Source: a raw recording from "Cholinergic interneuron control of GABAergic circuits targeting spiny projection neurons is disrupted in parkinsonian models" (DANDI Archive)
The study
The authors compare striatal circuits in healthy and Parkinson's-model mice, asking how cholinergic interneurons, which release acetylcholine, influence the GABAergic interneurons that regulate spiny projection neurons.

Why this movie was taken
It is one of many repeated trials, collected to measure electrically evoked acetylcholine release in control and Parkinson's-model mice. This is a control mouse (male, C57BL/6; mouse 3 of its group, slice 2, field 6, trial 2). A live 280 µm sagittal slice was imaged by two-photon microscopy (920 nm). GRAB-ACh3.0 is a membrane sensor that brightens when it binds extracellular acetylcholine. Left: fluorescence, fixed contrast. Right: dF/F against the 3 s before the pulse, black -20% to white +150%. The field is a disc 50 µm across; the black corners and central dot are unscanned. The clip runs from 0 to 12.28 s (240 frames, about 0.05 s apart; the raw file has 292). One electrical pulse is logged at 4.95 s, from a bipolar electrode outside the field. Frames are smoothed in space and over 3 frames in time; fine flicker is photon noise. Motion and bleaching are uncorrected. The record given does not list any drug for this trial. The recording was not chosen for its content and may be uneventful.

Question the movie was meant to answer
Does the sensor signal change around the pulse, and if so when, where and for how long?

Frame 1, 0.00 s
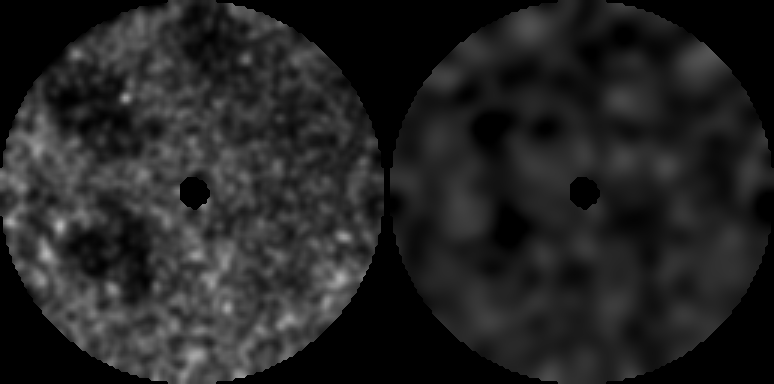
This patch of striatal neuropil is at rest, with no coordinated acetylcholine release under way before the pulse. GRAB-ACh3.0 sits on cell membranes, so its dense, grainy signal probably comes from finely packed dendrites and axons. The few dim patches roughly 10-15 µm across are probably cell bodies, perhaps of spiny projection neurons, whose interiors carry little membrane sensor; vessels or poorly labelled areas could look similar.

Acetylcholine here comes mainly from cholinergic interneurons, a small percentage of striatal neurons with enormously branched axons. In other work they fire spontaneously at a few hertz even in slices, acetylcholinesterase clears the transmitter quickly, and muscarinic autoreceptors restrain further release. Their acetylcholine excites several GABAergic interneuron types through nicotinic receptors, and so shapes inhibition of the projection neurons. The pulse should depolarise local axons, open their calcium channels and drive vesicle fusion; the sensor will then report the balance of release and clearance, filtered by its own kinetics.

For now, dF/F stays near zero, with weak patches scattered above and below baseline, mostly as expected from photon noise. Any tonic acetylcholine is already included in the baseline, so this flat map means no change from rest, rather than no acetylcholine.

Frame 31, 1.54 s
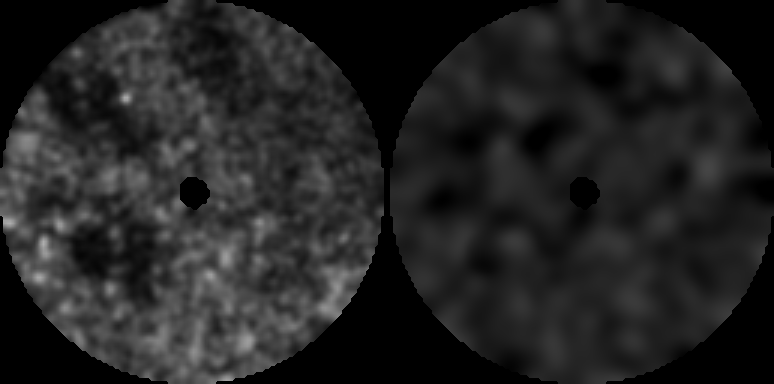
The neuropil stays at rest: over these 1.5 s acetylcholine release and clearance remain in balance, with no coordinated rise in GRAB-ACh3.0 signal. Weak dF/F patches appear and vanish at unrelated places from moment to moment, as photon noise would, and none grows, spreads or returns to one site as a release hotspot should.

The dim, probable cell bodies keep their positions, so the tissue is stable enough for a later change to be read as sensor activation rather than movement.

Cholinergic interneurons in slices often fire on their own, so some may be active here. If so, their single spikes, unsynchronised across neurons, probably release too little acetylcholine at once, cleared too fast by acetylcholinesterase, to stand above this noise. Silent axons would look the same, so the flat trace cannot tell quiet interneurons from steadily firing ones.

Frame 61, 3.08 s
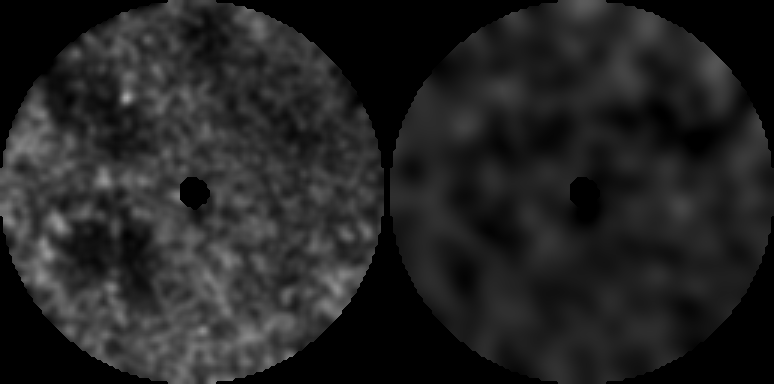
The neuropil remains at rest, and no acetylcholine event occurs between 1.54 and 3.08 s. The faint rise at the disc's edge in the current frame is no larger than patches that came and went elsewhere within a quarter of a second, and it was not building up beforehand, so it is most likely noise rather than release from a local axon.

Most of this interval falls within the 3 s baseline window, so an average near zero is partly built in. The earliest frames, from before that window, sat about 2-3% higher, so the sensor signal is sinking slowly, by a little under 1% per second. Slight bleaching is the likeliest reason; a slow fall in tonic acetylcholine is not excluded.

The largest dim area repeatedly resolves into two lobes with a brighter strip between them. Each lobe is only about 5-6 µm across, small for a whole cell body, whereas the pair spans about 11 µm. They could be one projection neuron crossed by a sensor-bearing process or internal structure, or two neighbouring cells cut off-centre.

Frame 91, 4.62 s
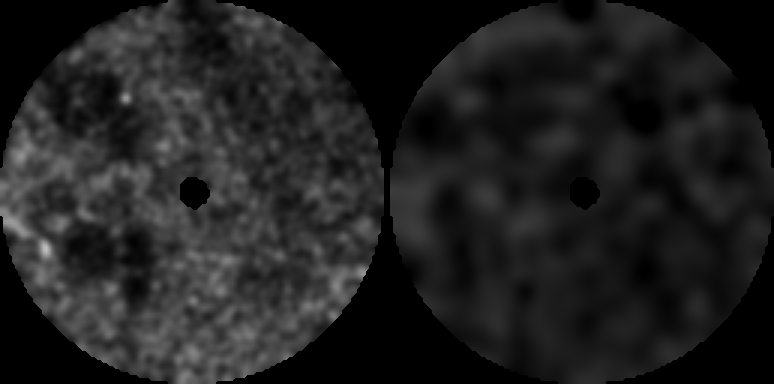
The neuropil is still at rest a third of a second before the pulse, with no acetylcholine event between 3.08 and 4.62 s. The broadest faint dF/F rise, in the neuropil near the field centre at 4.11 s, has largely gone by 4.37 s. A small spontaneous release could look like this, but so could noise, and it is too weak and isolated to count as an event. Cholinergic interneurons may therefore be firing, but they produce no detectable synchronous release here.

The large dim area keeps the same two lobes and dividing strip as before, so the division is a fixed structure rather than noise, but it still fits one cell body with a strip of membrane as well as two adjoining ones. A bright punctum beside the other dim patch recurs at one place without a matching sustained dF/F rise, so it is probably a sensor-rich or autofluorescent structure rather than a release site.

This steady state is the reference for the pulse: a rapid, field-wide rise just after 4.95 s would be hard to attribute to ongoing spontaneous activity.

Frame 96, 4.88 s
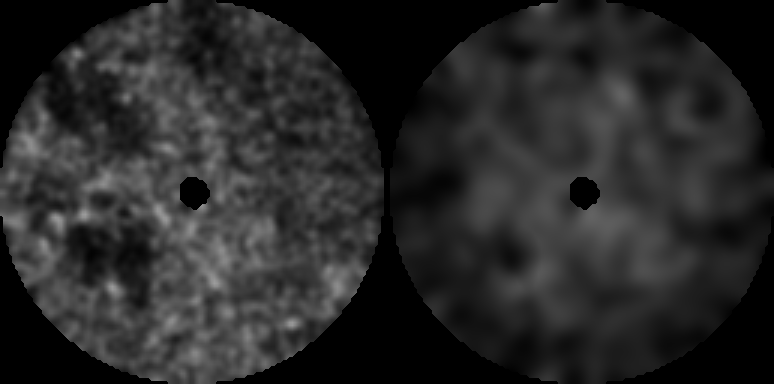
The neuropil appears to begin releasing acetylcholine: after staying at rest through 4.83 s, GRAB-ACh3.0 rises in a single frame across most of the central field, to very roughly 20-30% dF/F. Earlier noise patches were small and unconnected, whereas this rise is broad and coherent, as expected if many cholinergic axons fire together.

It appears just before the logged 4.95 s pulse, but the three-frame smoothing blends in the next frame, which probably spans the pulse, so this is most likely the start of the evoked response rather than spontaneous release.

The outer neuropil stays near baseline. That need not mean release starts centrally: if the disc is scanned in a spiral, as its shape suggests, centre and edge are sampled at different moments around the pulse. A real central hotspot remains possible, and the following frames should show whether the edge catches up.

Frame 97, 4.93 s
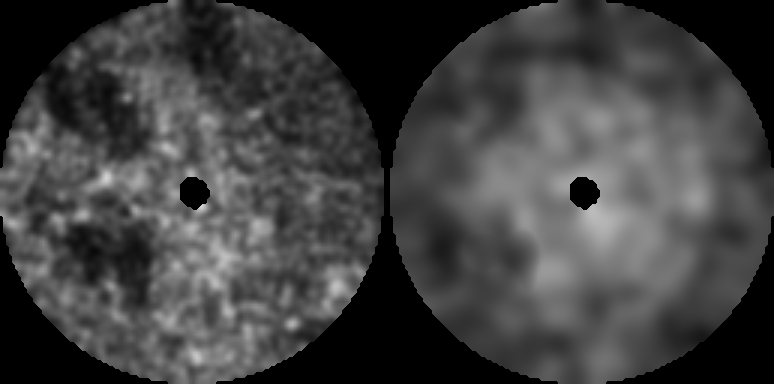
Acetylcholine release is now evident through the neuropil: in one further 0.05 s frame, GRAB-ACh3.0 climbs in the central field from about 20% to roughly 60-70% dF/F. A rise this fast and broad fits one volley invading many cholinergic axons together, calcium entry triggering vesicle fusion, and transmitter outpacing acetylcholinesterase. Transmitter diffusing from a single site would more likely leave a steep local peak.

The outer neuropil has also left baseline, reaching about 20%. This weakens the idea of a purely central hotspot and favours centre and edge being sampled at different times. This frame probably begins before the logged pulse and ends after it, so neuropil scanned early in the frame would miss the response that neuropil scanned later already shows. Frame smoothing also makes an abrupt step look gradual.

The probable cell bodies gain less light than nearby neuropil, in keeping with their low resting signal, as expected if their interiors hold little membrane sensor. Brighter patches within the neuropil may reflect denser release sites, but noise could produce them too.

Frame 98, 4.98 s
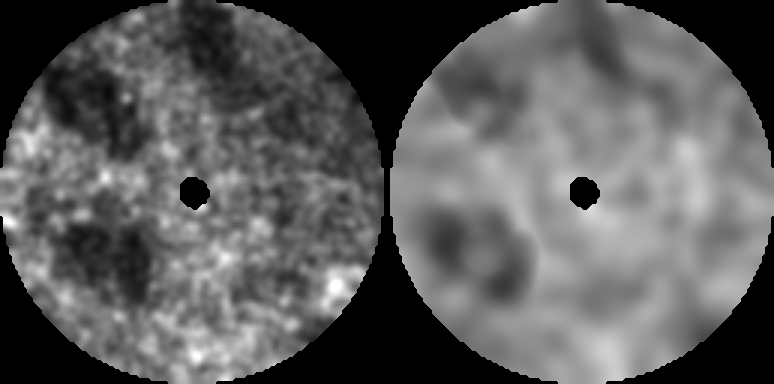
The whole patch of neuropil is now bathed in released acetylcholine. The outer neuropil jumps in one frame from about 20% to roughly 65-70% dF/F, approaching the centre, which climbs more slowly to about 80-90%. This catch-up argues strongly against the central hotspot left open earlier. It fits near-simultaneous release across the field, with centre and edge sampled at different moments, better than a wave of transmitter spreading outward.

The smaller central step suggests that the centre already made most of its climb in the frame spanning the pulse, and that the main burst of vesicle fusion there is over; frame smoothing spreads so abrupt a rise across its neighbours.

The probable cell bodies look weak at about 50-60%, but the dF/F map damps dim areas: their interiors rise roughly in proportion to their resting light and simply gain less than half as much as neuropil, as sensor-poor interiors overlaid by some blurred neuropil light would. The elongated dim area at the field's edge, which could be a vessel, responds weakly even so. Such broad release could reach many GABAergic interneuron processes at once.

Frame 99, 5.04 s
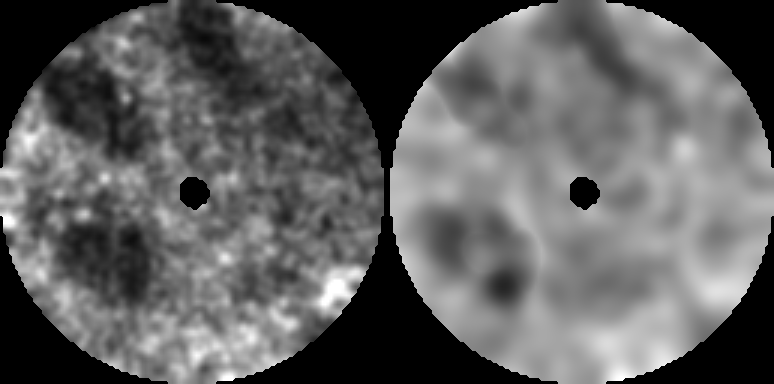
The acetylcholine response has reached its crest across this patch. In the central neuropil, GRAB-ACh3.0 stops climbing and eases to about 70-75% dF/F, while the outer neuropil edges up to about 75-90%, with a few brighter patches. The whole visible rise took about 0.15 s, but frame smoothing stretches it, so at any one place the true rise probably took no more than one or two frames, as expected from one brief volley of vesicle fusion. Acetylcholinesterase and diffusion probably now match or exceed any remaining release, although sensor unbinding also limits how fast the signal can fall.

The centre, which rose first, also levels off first, as a fixed difference in sampling time would produce, though somewhat stronger outer release is possible.

A sensor-rich structure at the field's margin reaches roughly 130%, so it carries functional sensor rather than only autofluorescence. By contrast, a spot bordering the paired dim lobes, brighter than average at rest, stays near baseline. It is probably an autofluorescent granule or sensor trapped inside a cell, out of reach of extracellular acetylcholine. The poorly responding band at another margin now looks narrow and elongated, which favours a small vessel or thick process over a rounded cell body.

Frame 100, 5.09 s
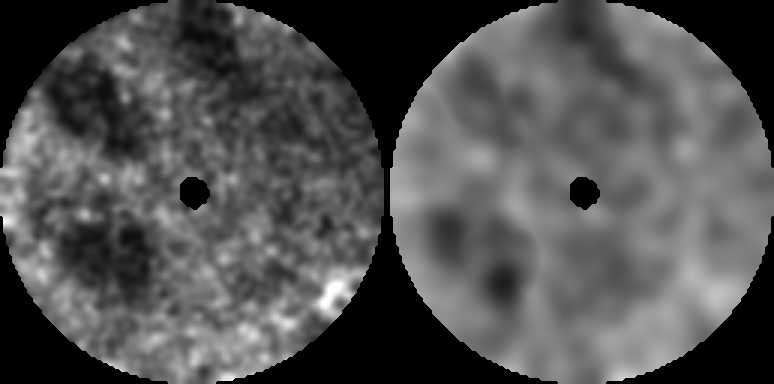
Clearance now clearly outpaces release: GRAB-ACh3.0 falls across the whole patch in one frame, from about 70-75% to 50-55% dF/F in the central neuropil and from about 75-90% to 60-70% in the outer neuropil. A fall this broad, right after the crest, fits a single brief volley of vesicle fusion, with acetylcholinesterase and diffusion removing the transmitter. In other striatal slices, an acetylcholinesterase inhibitor prolonged this sensor's response to a single pulse without changing its peak (PMC13449880). Muscarinic autoreceptors may help limit further release, but this movie cannot isolate them. The signal still lags free acetylcholine because the sensor must unbind.

The outer neuropil is now near where the centre was one frame earlier, so its lag persists through rise and fall. A fixed scan order would produce this if the edge is sampled before the centre: edge tissue already scanned when the pulse arrived had to wait for the next frame.

The sensor-rich marginal structure stays highest, near 105%, but falls too, so it probably senses the same transient rather than sustaining its own release. The elongated band remains a weak responder.

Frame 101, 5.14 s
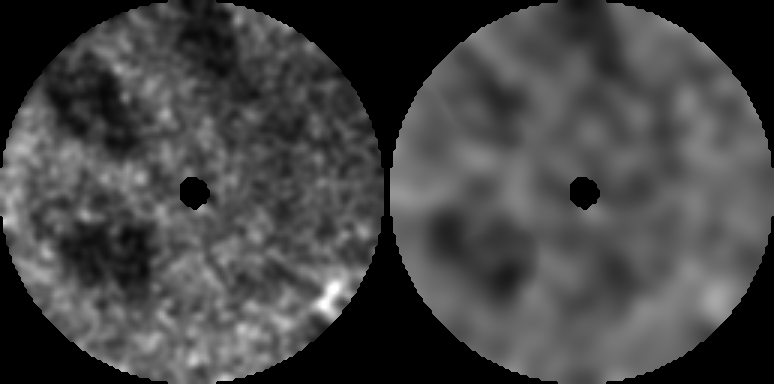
Acetylcholine clearance still dominates: GRAB-ACh3.0 falls again across the patch, from about 50-55% to 40% dF/F in the central neuropil and from about 60-70% to 45-50% in the outer neuropil. The centre has lost roughly half its peak signal within about 0.15 s of cresting, which leaves little room for sustained release and fits one brief volley followed by removal through acetylcholinesterase and diffusion.

The central drop is smaller than in the previous frame, as expected if the sensor relaxes faster when more of it is bound, though noise and frame smoothing make two steps a weak test of the decay's shape. The outer neuropil again sits near the centre's level one frame earlier, so the lag still looks like scan timing.

The sensor-rich marginal structure falls in parallel, to about 85-90%, so its greater height reflects a larger response rather than prolonged release. The paired lobes are down to roughly 20-30% in the damped dF/F map. Relative to their own dim resting light they have fallen about as far as the neuropil, so they share its time course.

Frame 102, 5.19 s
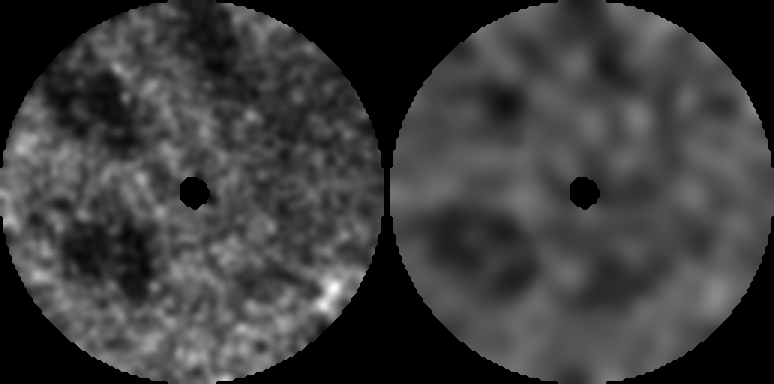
Acetylcholine removal continues but the fall is slowing. GRAB-ACh3.0 eases from about 40% to 30% dF/F in the central neuropil and from about 45-50% to 35% in the outer neuropil. Successive central losses now shrink over three frames, which strengthens the earlier suggestion of a roughly exponential relaxation, with a time constant near 0.2 s. That rate combines transmitter clearance, sensor unbinding and frame smoothing, so free acetylcholine may already be much nearer rest than the sensor suggests.

The outer neuropil remains close to the centre's previous level while the gap between them narrows, as a fixed scan lag on a slowing decay would produce.

No patch rises against the general decline beyond the usual noise, so the axons show no detectable second round of release. The sensor-rich marginal structure drops to roughly 65-75%. The probable cell bodies stand out less as the surrounding neuropil falls toward them, as expected of areas with little sensor rather than a delayed response.

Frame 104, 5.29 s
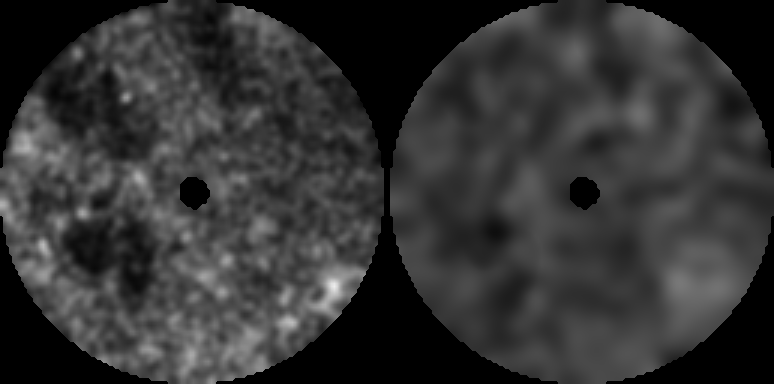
The acetylcholine transient is in its tail. Over about 0.1 s, GRAB-ACh3.0 eases from about 30% to 20% dF/F in the central neuropil and from about 35% to 20-25% in the outer neuropil. The loss per frame is now much smaller than just after the crest, which further supports a roughly exponential relaxation. Free acetylcholine has probably been largely removed by acetylcholinesterase and diffusion, with sensor unbinding and frame smoothing stretching what remains.

Centre and edge now nearly converge, as a fixed scan lag on a flattening decay predicts.

The neuropil around the sensor-rich marginal structure is the exception: a patch several micrometres wide stays near 40-50% through both new frames, about twice the surrounding level. Its higher peak explains part of this, but it has now stopped falling in step with its surroundings. Slower local clearance or a little lingering release could explain the rest; two noisy frames do not settle it.

The probable cell bodies largely merge with the fading neuropil, apart from a spot near baseline at the paired lobes.

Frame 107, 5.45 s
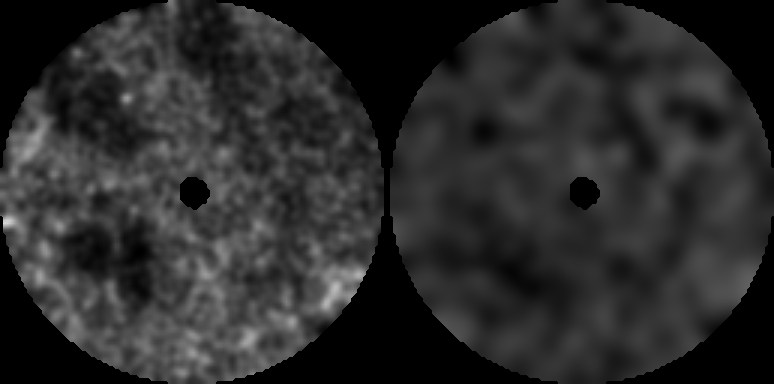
The patch of neuropil has almost returned to rest. Over about 0.15 s GRAB-ACh3.0 slips from about 20% to 10% dF/F in most of the neuropil, with centre and edge now hard to tell apart. Scattered spots sit at or slightly below baseline and shift between frames, as noise did before the pulse. Acetylcholinesterase and diffusion have therefore probably removed most of the evoked acetylcholine within about half a second of the pulse. The small positive residue could be sensor still unbinding or a trace of transmitter.

The neuropil around the sensor-rich marginal structure falls only to about 30-35%, roughly three times the surrounding level. Its peak was only about 1.3-1.4 times higher, so peak height alone no longer explains the excess, which also exceeds the usual patch-to-patch noise. Slower local clearance or a little lingering release is now the better reading, though one trial cannot choose between them.

No second rise appears, so any rebound firing of cholinergic interneurons is not detectable here. The probable cell bodies keep their positions, so movement does not explain the decline.

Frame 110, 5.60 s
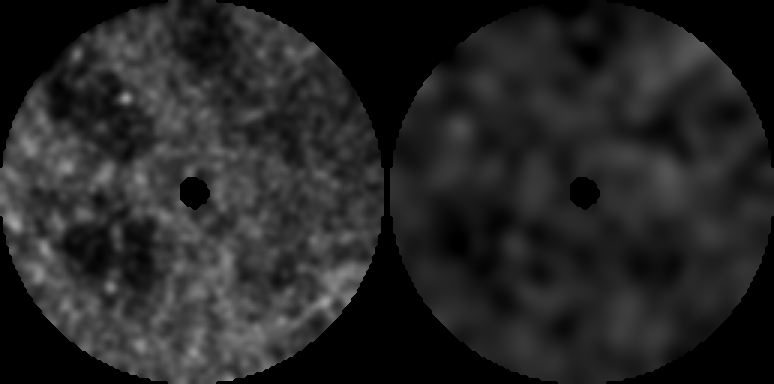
The neuropil is now close to rest: over about 0.15 s GRAB-ACh3.0 slips from about 10% to roughly 0-10% dF/F, and rises and dips scattered across the patch again resemble the pre-pulse noise. The evoked acetylcholine has probably been almost entirely cleared about 0.65 s after the pulse. Any small positive residue could be sensor still unbinding, a trace of transmitter or slow baseline drift, and this interval cannot separate them.

The neuropil around the sensor-rich marginal structure catches up, falling from about 30-35% to roughly 10%. Its late excess was therefore brief, about 0.2-0.3 s. That fits slightly slower local clearance, or release that ended soon after the volley, and gives no sign of a source that kept releasing.

A faint arc near the field centre reaches about 20-25% in the last two frames. Those frames share smoothed data and the rise is no larger than other flicker, so it is not evidence of renewed release. Cholinergic axons show no detectable synchronous second volley.

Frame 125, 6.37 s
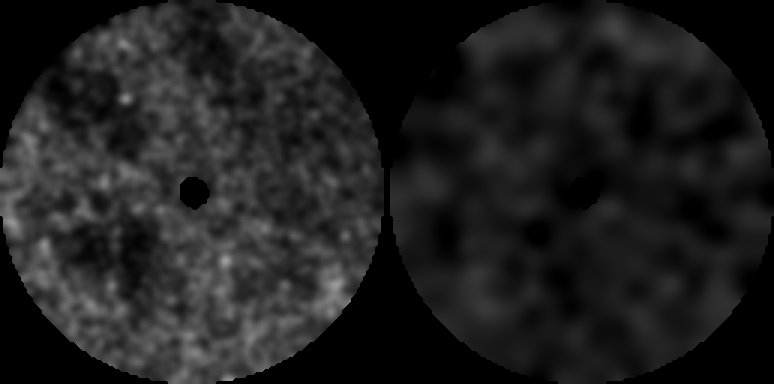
The neuropil completes its return to rest: from 5.60 s GRAB-ACh3.0 slips from roughly 4% dF/F on average to zero by about 5.86 s, then to slightly below at 6.37 s. The small positive residue was therefore mostly a fading tail, from unbinding sensor or the last traces of transmitter, and acetylcholinesterase and diffusion have probably finished removing the evoked acetylcholine within about 0.9 s of the pulse.

The faint central arc fades without building, and a similar patch near the centre at 5.86 s is gone by 6.11 s, so neither marks renewed release by cholinergic axons.

The neuropil in the current frame averages about 4% below baseline. In other work, cholinergic interneurons can pause after strong activation, which would lower tonic acetylcholine. However, the slow decline already present before the pulse would by itself put the signal about 2-3% low by now, and noise could supply the rest, so the dip is weak evidence for a pause.

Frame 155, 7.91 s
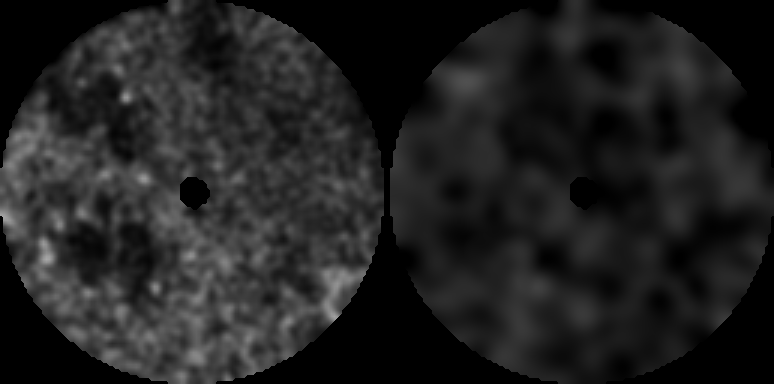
The neuropil is back at rest, with acetylcholine release and clearance again in balance. From 6.63 to 7.91 s GRAB-ACh3.0 stays about 1-2% below zero dF/F on average, and most weak rises and dips change place between frames, as they did before the pulse. The deeper field-wide dip at 6.37 s does not persist. A brief pause in cholinergic interneuron firing could recover this way, but so small a dip is more simply noise on top of the slow decline, probably bleaching, that began before the pulse.

One weak rise does recur, at the border of the dim probable cell body that has the bright punctum beside it. It reaches roughly 20-25% at 7.40 and 7.91 s but is faint or absent in between. The low resting signal there magnifies noise, and a slight shift of the cell's edge could add to it; intermittent local release is possible but unproven.

Cholinergic axons show no detectable synchronous rebound up to about 3 s after the pulse, although unsynchronised tonic firing may well have resumed unseen.

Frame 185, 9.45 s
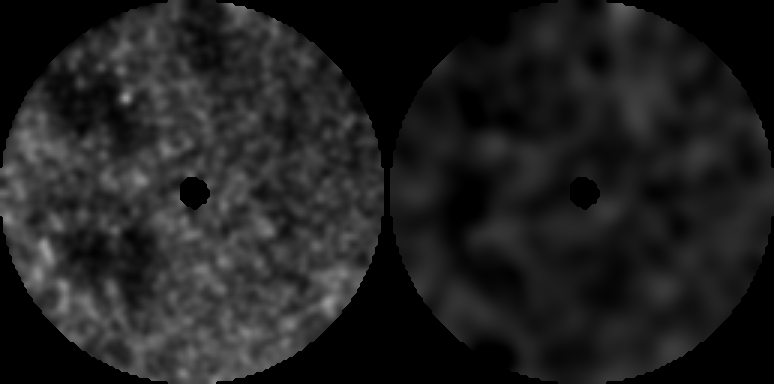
The neuropil stays at rest: between 7.91 and 9.45 s acetylcholine release and clearance remain near balance, with no synchronous volley from cholinergic axons up to about 4.5 s after the pulse. Field-wide GRAB-ACh3.0 wanders from about 2% below zero dF/F up to zero near 8.5 s and back to about 3% below. These slow wanderings are small and go both ways, so they leave no sign of a prolonged fall in tonic acetylcholine, while slight bleaching could lie beneath them.

The recurring rise at the border of the dim probable cell body does not persist, and that area sits near or below baseline by 9.45 s, so noise now explains it better than intermittent release. Two other weak rises, roughly 20-40% at their strongest, appear in the neuropil: one between the probable cell bodies and the field centre at 8.17 and 8.68 s, the other near the elongated dim band from 8.94 to 9.45 s. Both vary in shape and stay within the usual flicker, so spontaneous local release is possible but unsupported.

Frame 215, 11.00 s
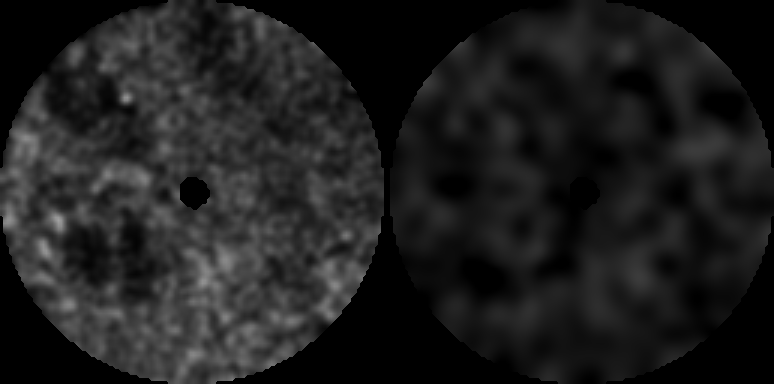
The neuropil remains at rest. Between 9.45 and 11.00 s cholinergic axons produce no detectable synchronous volley up to about 6 s after the pulse. Field-wide GRAB-ACh3.0 sinks from about 3% to nearly 5% below zero dF/F. This continues, at a similar pace, the decline seen before the pulse, so slight bleaching explains it better than a pulse-driven fall in tonic acetylcholine, though a small real fall could be mixed in.

The strongest local rise, very roughly 40% at the field's margin at 9.97 s, is gone by 10.22 s, when nearby neuropil sits below baseline. A brief spontaneous release could do this, but so could noise, to which the dim margin is prone. The weak rise near the elongated dim band also breaks up and fades, which further favours flicker over persistent local release.

The probable cell bodies and the bright punctum hold their positions, so the tissue has not visibly shifted, and the evoked response appears fully reversible at this resolution.

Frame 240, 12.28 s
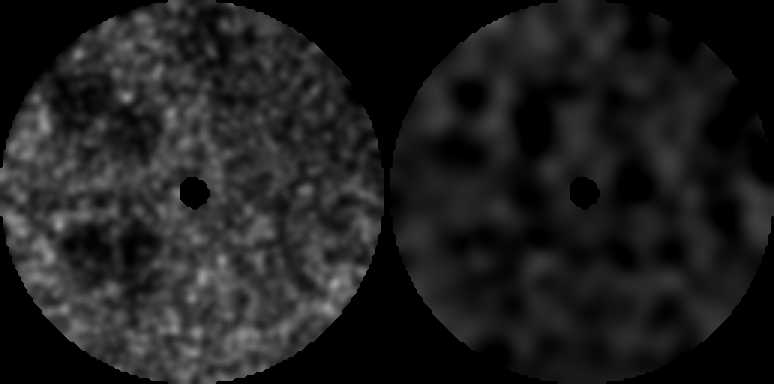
The neuropil stays at rest to the end of the recording, with no acetylcholine event between 11.00 and 12.28 s. Field-wide GRAB-ACh3.0 sits about 4-6% below zero dF/F, the end of a slow decline that ran at a similar pace before the pulse and so is probably bleaching. Weak local rises of about 20-40% change place between frames without building. The last frame is patchier, with deeper dips, including beside the dim probable cell body with the bright punctum. The rises and dips are unconnected, so this is more likely noise, perhaps from less averaging at the clip's end, than altered release.

Overall, the pulse evoked one field-wide acetylcholine transient: it crested within about 0.1 s, roughly halved in a further 0.1-0.15 s and was nearly gone by 0.65 s. The simplest explanation is one synchronous volley in cholinergic axons, followed by acetylcholinesterase and diffusion clearing the transmitter. No second volley is detectable over the remaining 7 s, but unsynchronised tonic firing, or a small lasting change in it, would escape this measurement. This single trial cannot show which receptors limited the release, or how GABAergic interneurons responded.

